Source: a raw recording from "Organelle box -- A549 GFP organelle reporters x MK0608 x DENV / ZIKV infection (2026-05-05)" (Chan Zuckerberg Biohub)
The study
Live human lung adenocarcinoma cells (A549), each well with one GFP organelle marker and one mCherry virus reporter, are imaged with or without dengue or Zika virus, in MK-0608 (an inhibitor of viral genome replication) or its solvent DMSO. From general knowledge, not the record: such sensors are anchored in the endoplasmic reticulum and move to the nucleus when cut by the viral protease.

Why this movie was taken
It is one field of many in a systematic collection, not chosen for what it shows. Well F3 is uninfected with 30 µM MK-0608, a drug-only control; companion wells are uninfected in DMSO (F2) and Zika-infected in DMSO (F4). Top left: GFP-TOMM20 (mitochondrial outer membrane), maximum projection that may miss part of the cell depth. Top right: label-free phase, one plane. Bottom left: mCherry pAL17 (ZIKV translocation sensor). Bottom right: merge, GFP green, mCherry magenta. 0.353 µm per pixel; only 4 frames, at 0, 6, 12 and 18 h after the first, so events between frames are unseen. Fixed contrast, gamma 0.7; bright parts can saturate. Bleaching, drift and focus are uncorrected.

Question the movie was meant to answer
In uninfected cells given MK-0608, do mitochondria, sensor distribution, cell shape or cell number change over 18 h, and if so, how?

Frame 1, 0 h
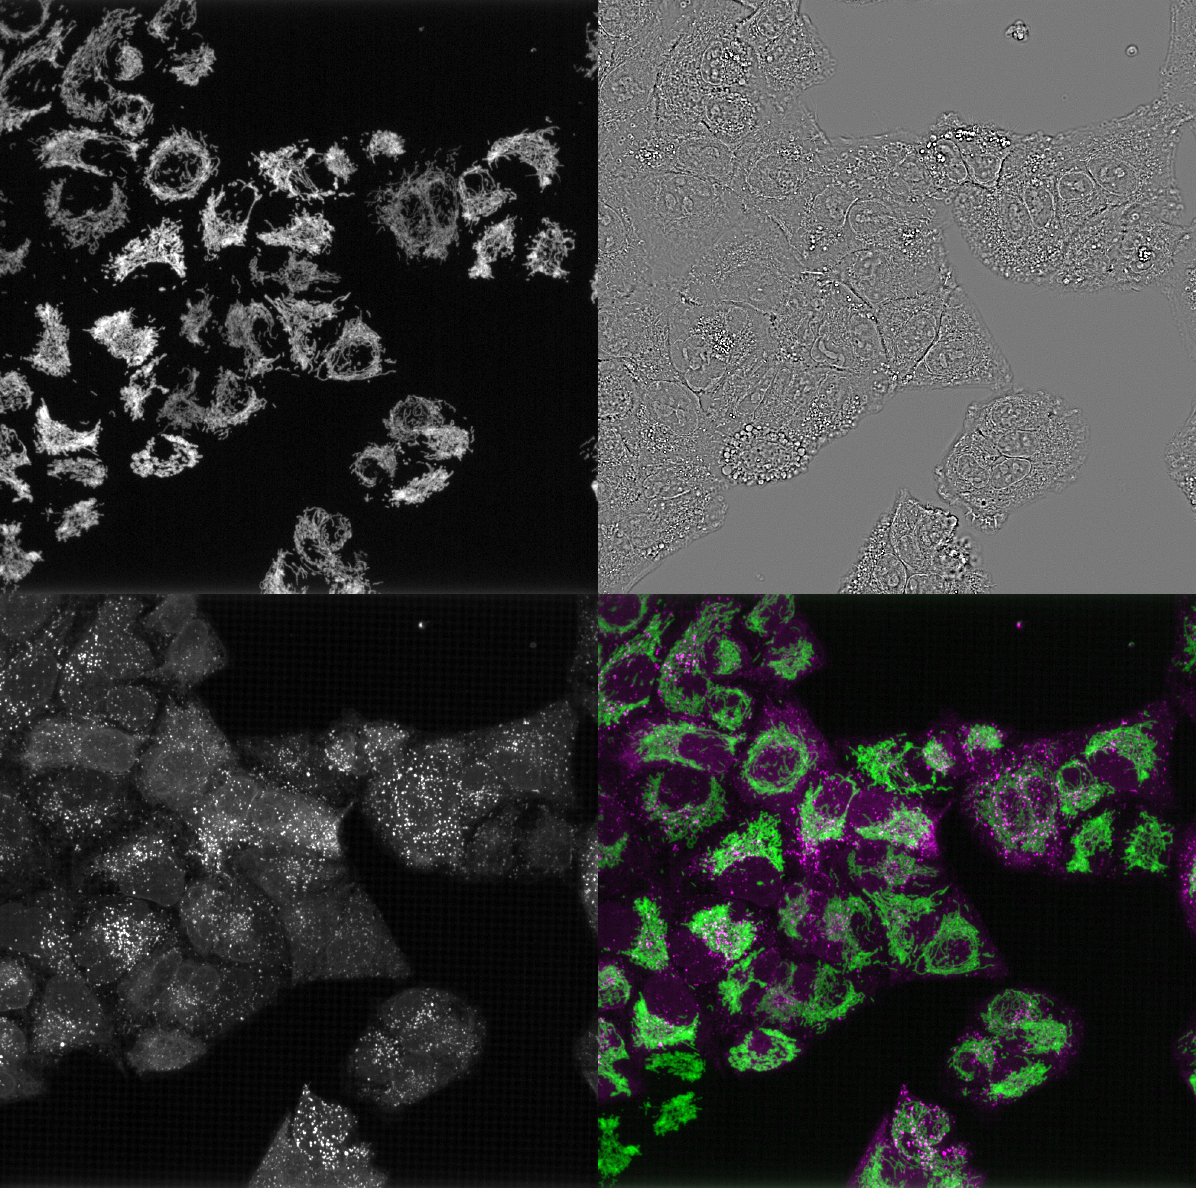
These A549 cells are lung epithelial cells that grow as cohesive islands, and here they form one large sheet and smaller clusters with about a third of the substrate still open for spreading. GFP-TOMM20 marks the mitochondrial outer membrane, whose shape reflects the balance of fusion, fission and transport along microtubules. The mCherry sensor should stay outside the nucleus unless a viral protease cuts it, and no virus was added. MK-0608 (7-deaza-2'-C-methyladenosine) is aimed at the viral RNA polymerase. In enzyme assays the related 2'-C-methyl-ATP, although a poor substrate, stops RNA extension by the mitochondrial RNA polymerase [PMC3499576], so mitochondria are a sensible place to look for drug toxicity.

At this first time point most cells look healthy: their mitochondria form threads and dense networks around or to one side of the nucleus, and phase shows flat, spread cells with distinct nuclei and nucleoli. TOMM20 level varies from cell to cell, probably through unequal expression. A large, dim cell has two close nuclei with mitochondria running between them. One cell at the lower sheet edge is packed with refractile vesicles or droplets, and its mitochondria are short and thick between them; other cells along the upper edge and inside the sheet also hold vesicles, so granular cells are already scattered here. The sensor is diffuse with many bright puncta, perhaps mCherry accumulating in lysosomes, where it stays fluorescent [PMC3931630], or aggregates; nuclei are mostly darker than the surrounding cytoplasm. The frame cannot say how long the drug has been present.

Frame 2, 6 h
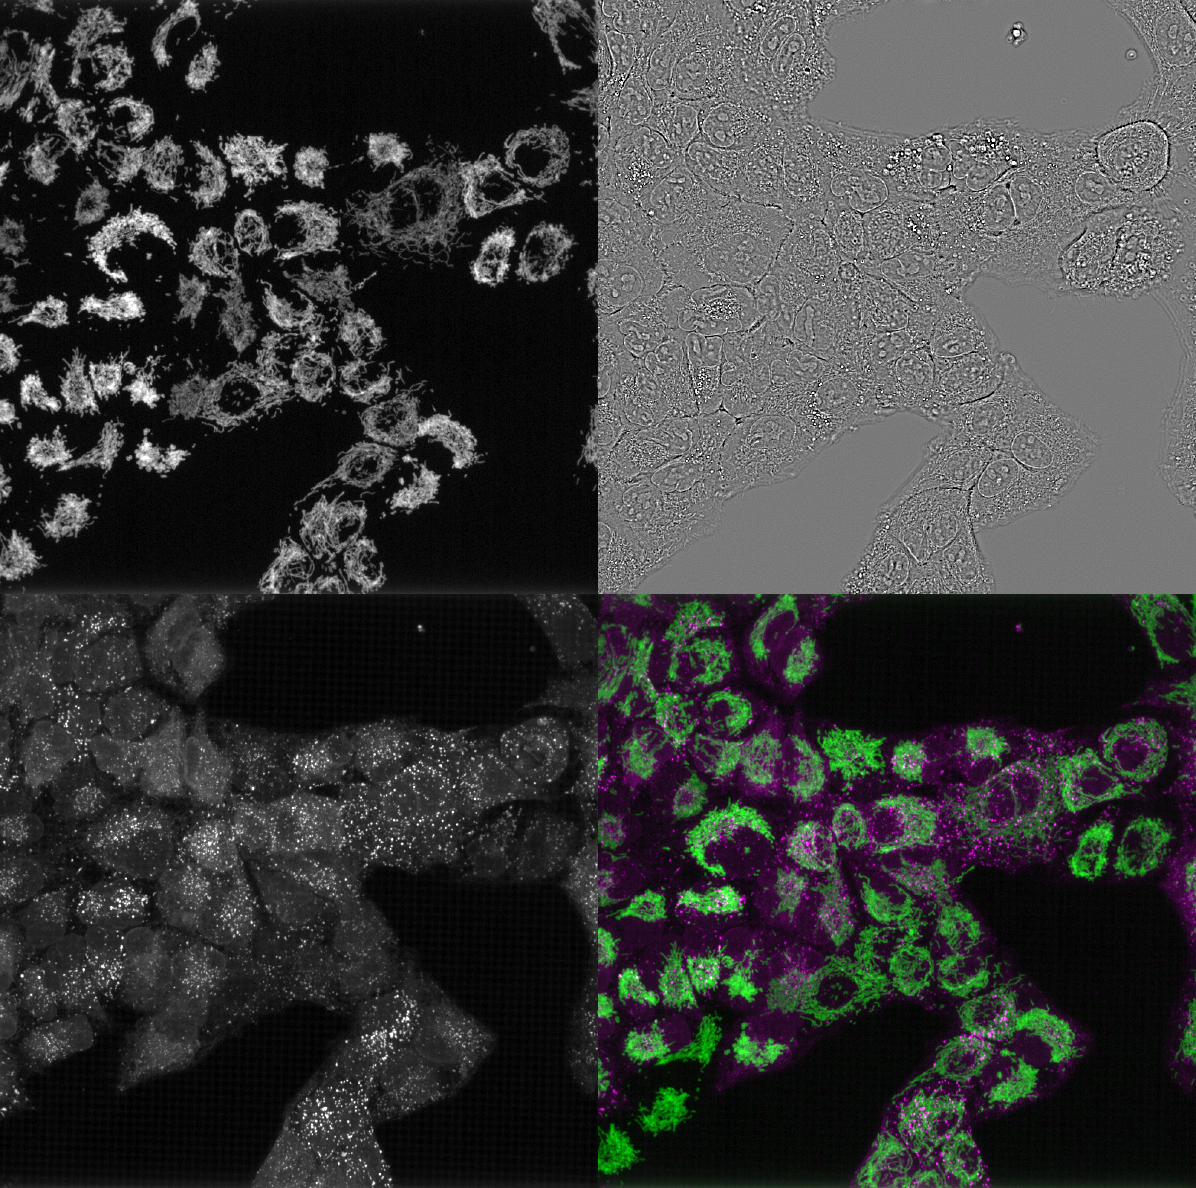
The A549 cells are closing gaps by spreading and crawling, and the islands are joining up: cells now cover about 71% of the field instead of 66%. The small four-cell cluster and the cluster below it form one continuous arm attached to the main sheet, with cell borders visible across the new junctions. At its right end, the sheet's narrow contact with the neighbouring cells has become a broad bridge below the upper gap. Such joining needs actin protrusion and adhesion, so motility continues in the drug. The sheet holds more, smaller mitochondrial networks, some in adjacent pairs, which suggests divisions, although migration into view could contribute and no division was caught.

Near that bridge one cell has rounded up, with a sharp outline, a ring of mitochondria and a granular nucleus without the clear nucleoli seen there at 0 h. This could be entry into mitosis, or only a thickened cell. Two neighbours below it are also compact and vesicle-rich, with intact networks.

TOMM20 still marks threads and dense perinuclear networks, without general fragmentation. The large, dim cell keeps long, spread filaments and the strand between its two nuclei. Where the vesicle-packed cell sat on the lower edge, a flat cell has the same diffuse, puncta-poor sensor and short, thick mitochondria but no vesicle crowd; it is probably the same cell, recovered. Vesicle-rich cells remain on the upper edge.

The brightest sensor puncta are slightly weaker while the diffuse signal is not, and there is no clear nuclear shift.

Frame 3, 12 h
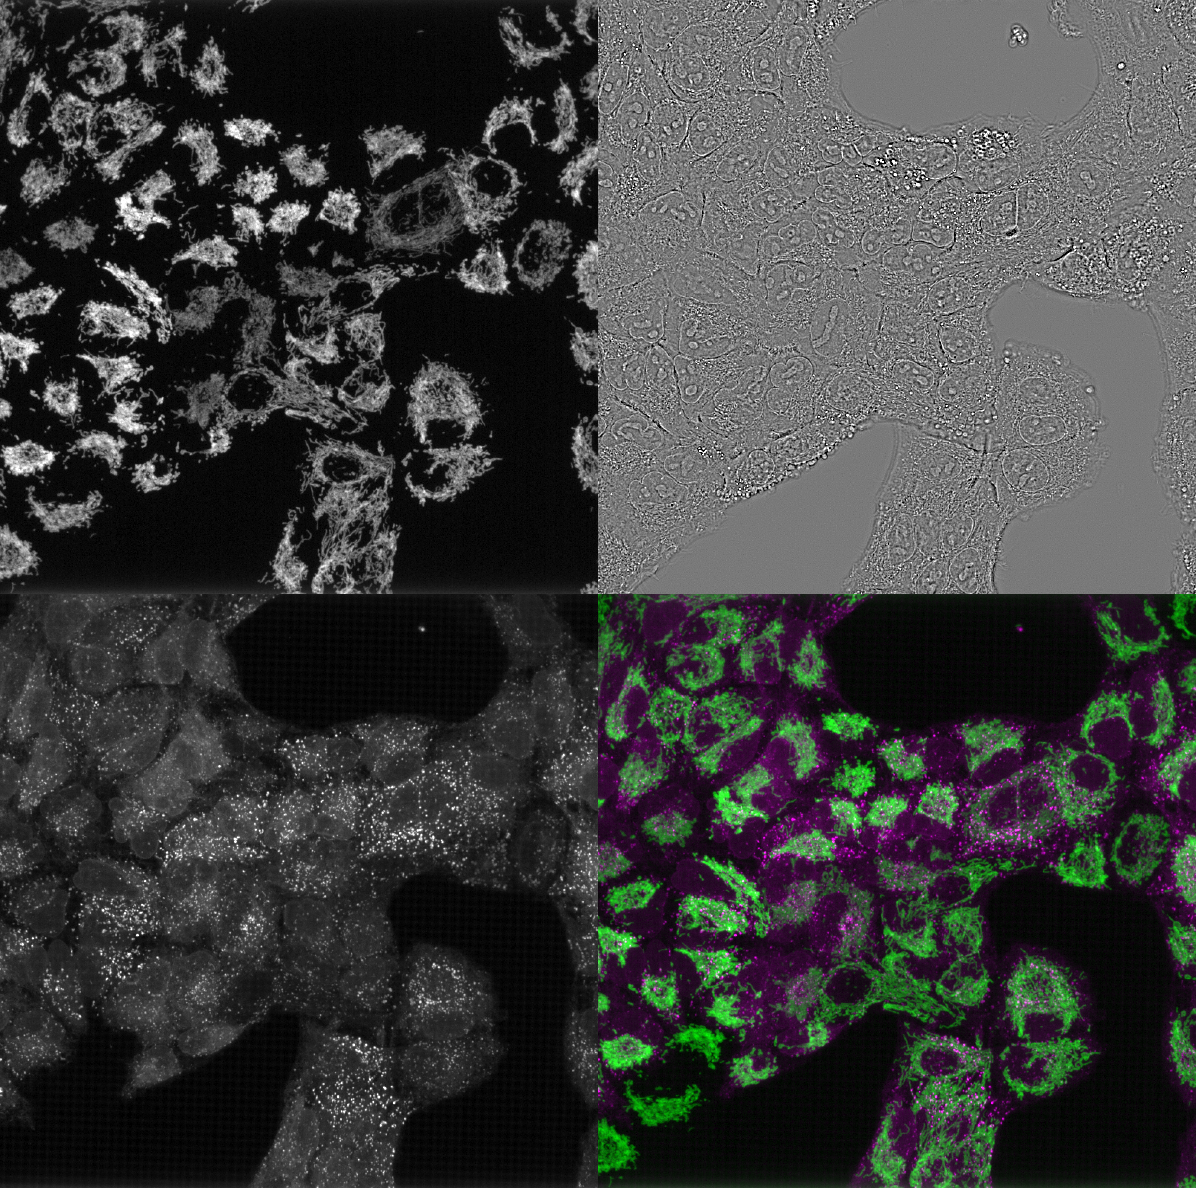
The A549 cells keep spreading and crawling, and cover rises from about 71% to 79% of the field. They advance on every side of the upper gap, which shrinks by about a quarter within the view, and on the openings either side of the arm. The rounded cell at the bridge is gone, and two flat cells with similar sensor level and puncta lie side by side near its place. It may have divided, or flattened beside a neighbour; the six-hour gap hides which. Either way the rounding did not end in visible death. The compact pair below has not clearly flattened: both cells stay vesicle-rich and outlined, with intact mitochondrial networks.

Beside the arm, two cells, probably from the original four-cell cluster, form a broad lobe with widely spread mitochondria, as expected if protrusion and organelle transport still work. The large, dim cell has drawn its mitochondria into a denser oval around both nuclei, with the strand between them kept; it is probably binucleate, possibly from an earlier failed cytokinesis. Small, bright networks in neighbouring pairs again hint at divisions, none seen.

TOMM20 shows threads and dense networks, without general fragmentation, though a few bright cells hold short, clumped mitochondria. Sensor puncta persist, without clear nuclear accumulation. Vesicle-rich cells persist along the upper edge, and a granular strip appears at the lower edge where two cells share the diffuse, puncta-poor sensor of the earlier vesicle-packed cell, so granular cells remain local.

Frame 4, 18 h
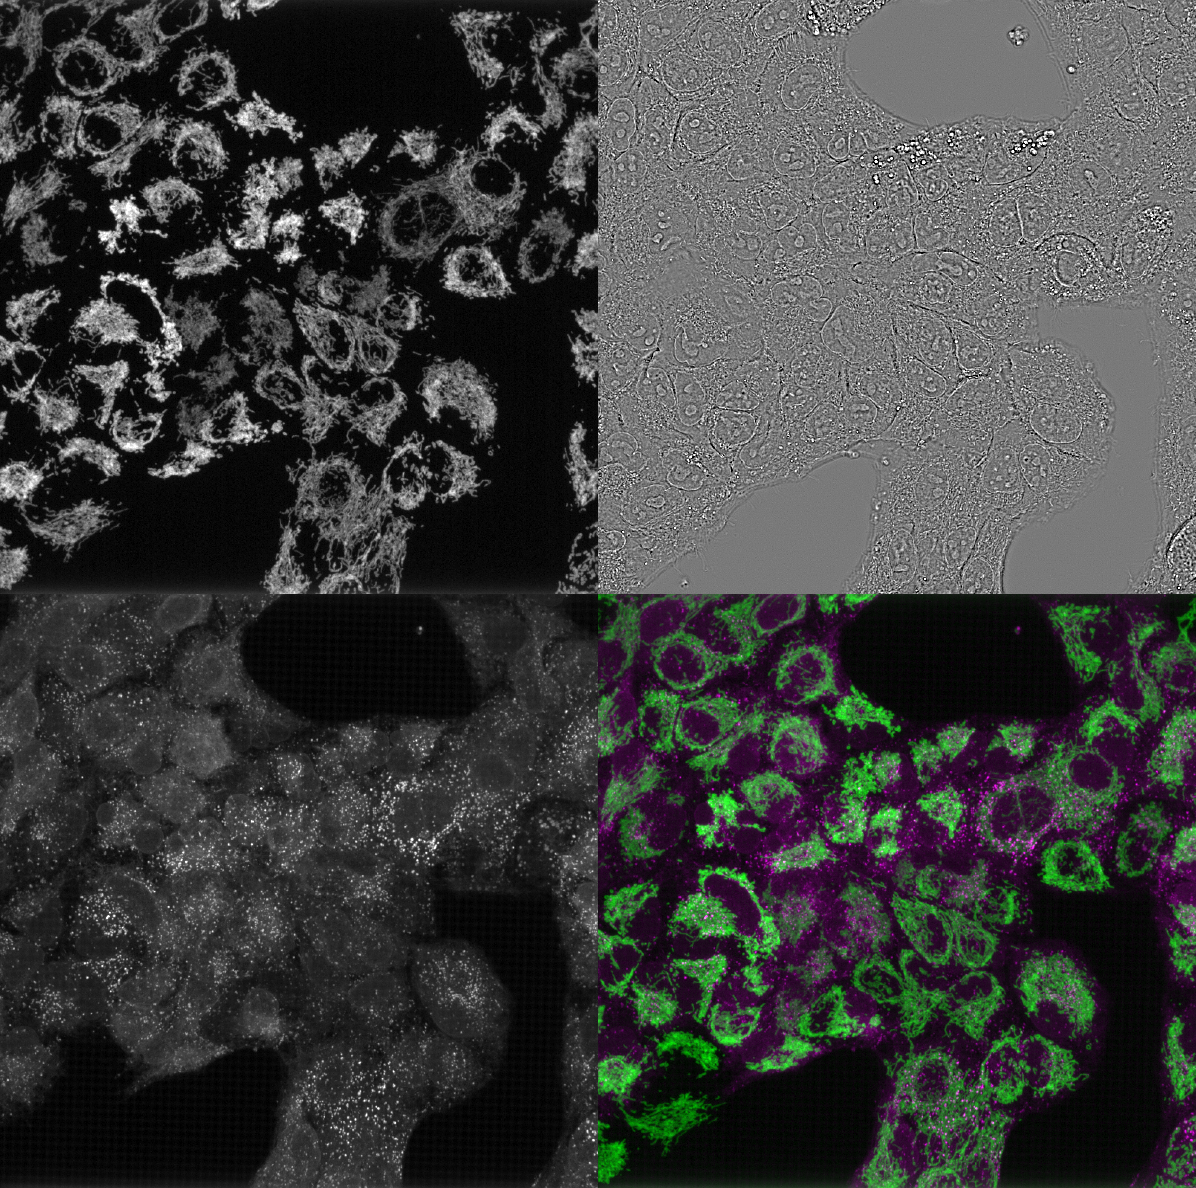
The A549 sheet keeps filling its openings, and cells now cover about 84% of the field: they have moved into the concave notch between sheet and lobe, and the upper gap is smaller by about a quarter again. Crowding, spreading and any unseen divisions could all push cells inward, so cell number cannot be separated from movement.

More cells now carry TOMM20 as a ring around the nucleus, partly because more cells are in view and probably because they reshape while packing together. Most networks remain threadlike, but a few bright cells in the middle of the sheet hold shorter, thicker, clumped mitochondria, including an arc that was more threadlike at 12 h. Average mitochondrial thickness across the field has not changed, so this is a few cells rather than a general response. It could be local stress, fission or crowding; short, dense networks also occur in uninfected DMSO fields, so it does not show drug toxicity. The probable binucleate cell keeps its internal strand.

The compact, vesicle-rich pair at the right end is still outlined, with mitochondria around the nuclei, so these cells persist rather than die. Another thick, sharply outlined cell appears at the lower right border of the view. Vesicle-rich cells persist at the upper edge, while the granular strip at the lower edge no longer stands out. The brightest sensor puncta are weaker while the diffuse signal holds, and puncta stay dense around the binucleate cell. Nuclei stay darker than cytoplasm in most cells, as expected without viral protease.

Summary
A549 cells form an epithelial sheet that spreads using actin-driven protrusion and cell-cell adhesion, while microtubule transport and fusion-fission balance arrange their mitochondria. At 0 h the cells formed one large sheet and separate clusters covering about 66% of the field; cover rose to 71, 79 and 84%. By 6 h the clusters had joined the sheet as an arm, the narrow contact below the upper gap had become a broad bridge, and one cell there had rounded up, perhaps to divide. By 12 h two flat cells lay near its place, while a compact, vesicle-rich pair beside it stayed outlined through 18 h. The upper gap, which runs out of view, halved over 18 h, and cells moved into the notch beside the arm. Mitochondria stayed mainly threadlike, with more perinuclear rings and a few bright, clumped networks by 18 h. Vesicle-rich cells persisted at the upper edge from 0 h, the packed cell on the lower edge probably cleared its vesicles by 6 h, and no widespread death followed. The sensor stayed diffuse and punctate, without clear nuclear accumulation, as expected without viral protease. Six-hour gaps make the identity of individual cells uncertain.

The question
The movie answers this largely as no gross change. The sensor does not shift to the nucleus: its median nucleus-to-cytoplasm ratio is about 0.8 at 0 and at 18 h, whereas clearly switched cells in a Zika-infected DMSO field reach about 3. Its brightest puncta lose about 30% of their signal while the diffuse signal does not fall; two uninfected DMSO fields dim similarly (about 25%), so this is not a drug effect, and turnover or bleaching could explain it. Cells spread and pack as DMSO cells do, whose cover rises from 51 to 77% and from 64 to 74%. Average mitochondrial thickness stays flat in both conditions; clumping is confined to a few cells. Nuclei counted roughly by eye rise from about 42 to 71, more than the covered area, but no division was caught and cells can enter the field, so proliferation is likely rather than established. Vesicle-rich cells and occasional rounded cells also occur in DMSO, so neither needs the drug. Two DMSO fields from one well cannot exclude subtle changes, and TOMM20 shape does not report respiration or mitochondrial transcription.

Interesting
1. One large, dim cell seems to hold two closely apposed nuclei, with a mitochondrial strand between them at all four times. It may have failed cytokinesis before filming, and its spread network condensed after 6 h. Confidence is moderate, because a border between two cells could look similar. Nuclear and membrane dyes with frequent imaging would test this.

2. Some of the brightest TOMM20 cells hold clumped mitochondria at 12 and 18 h. High GFP-TOMM20 expression might itself promote clustering, or the cells may be stressed or crowded. Confidence is low. Compare shape with expression cell by cell in drug and DMSO wells, and use a membrane-potential dye and endogenous TOMM20 staining.

3. Vesicle packing and sensor puncta do not always coincide: the vesicle-packed edge cell at 0 h has few bright puncta, while many ordinary cells have plenty. They are probably different compartments, perhaps lipid droplets or vacuoles versus lysosomal mCherry. Confidence is moderate for the mismatch and low for the identities. Lipid-droplet and lysosome dyes would test this. The vesicles of that cell also seem reversible, since a flat cell with the same sensor pattern holds its place at 6 h.

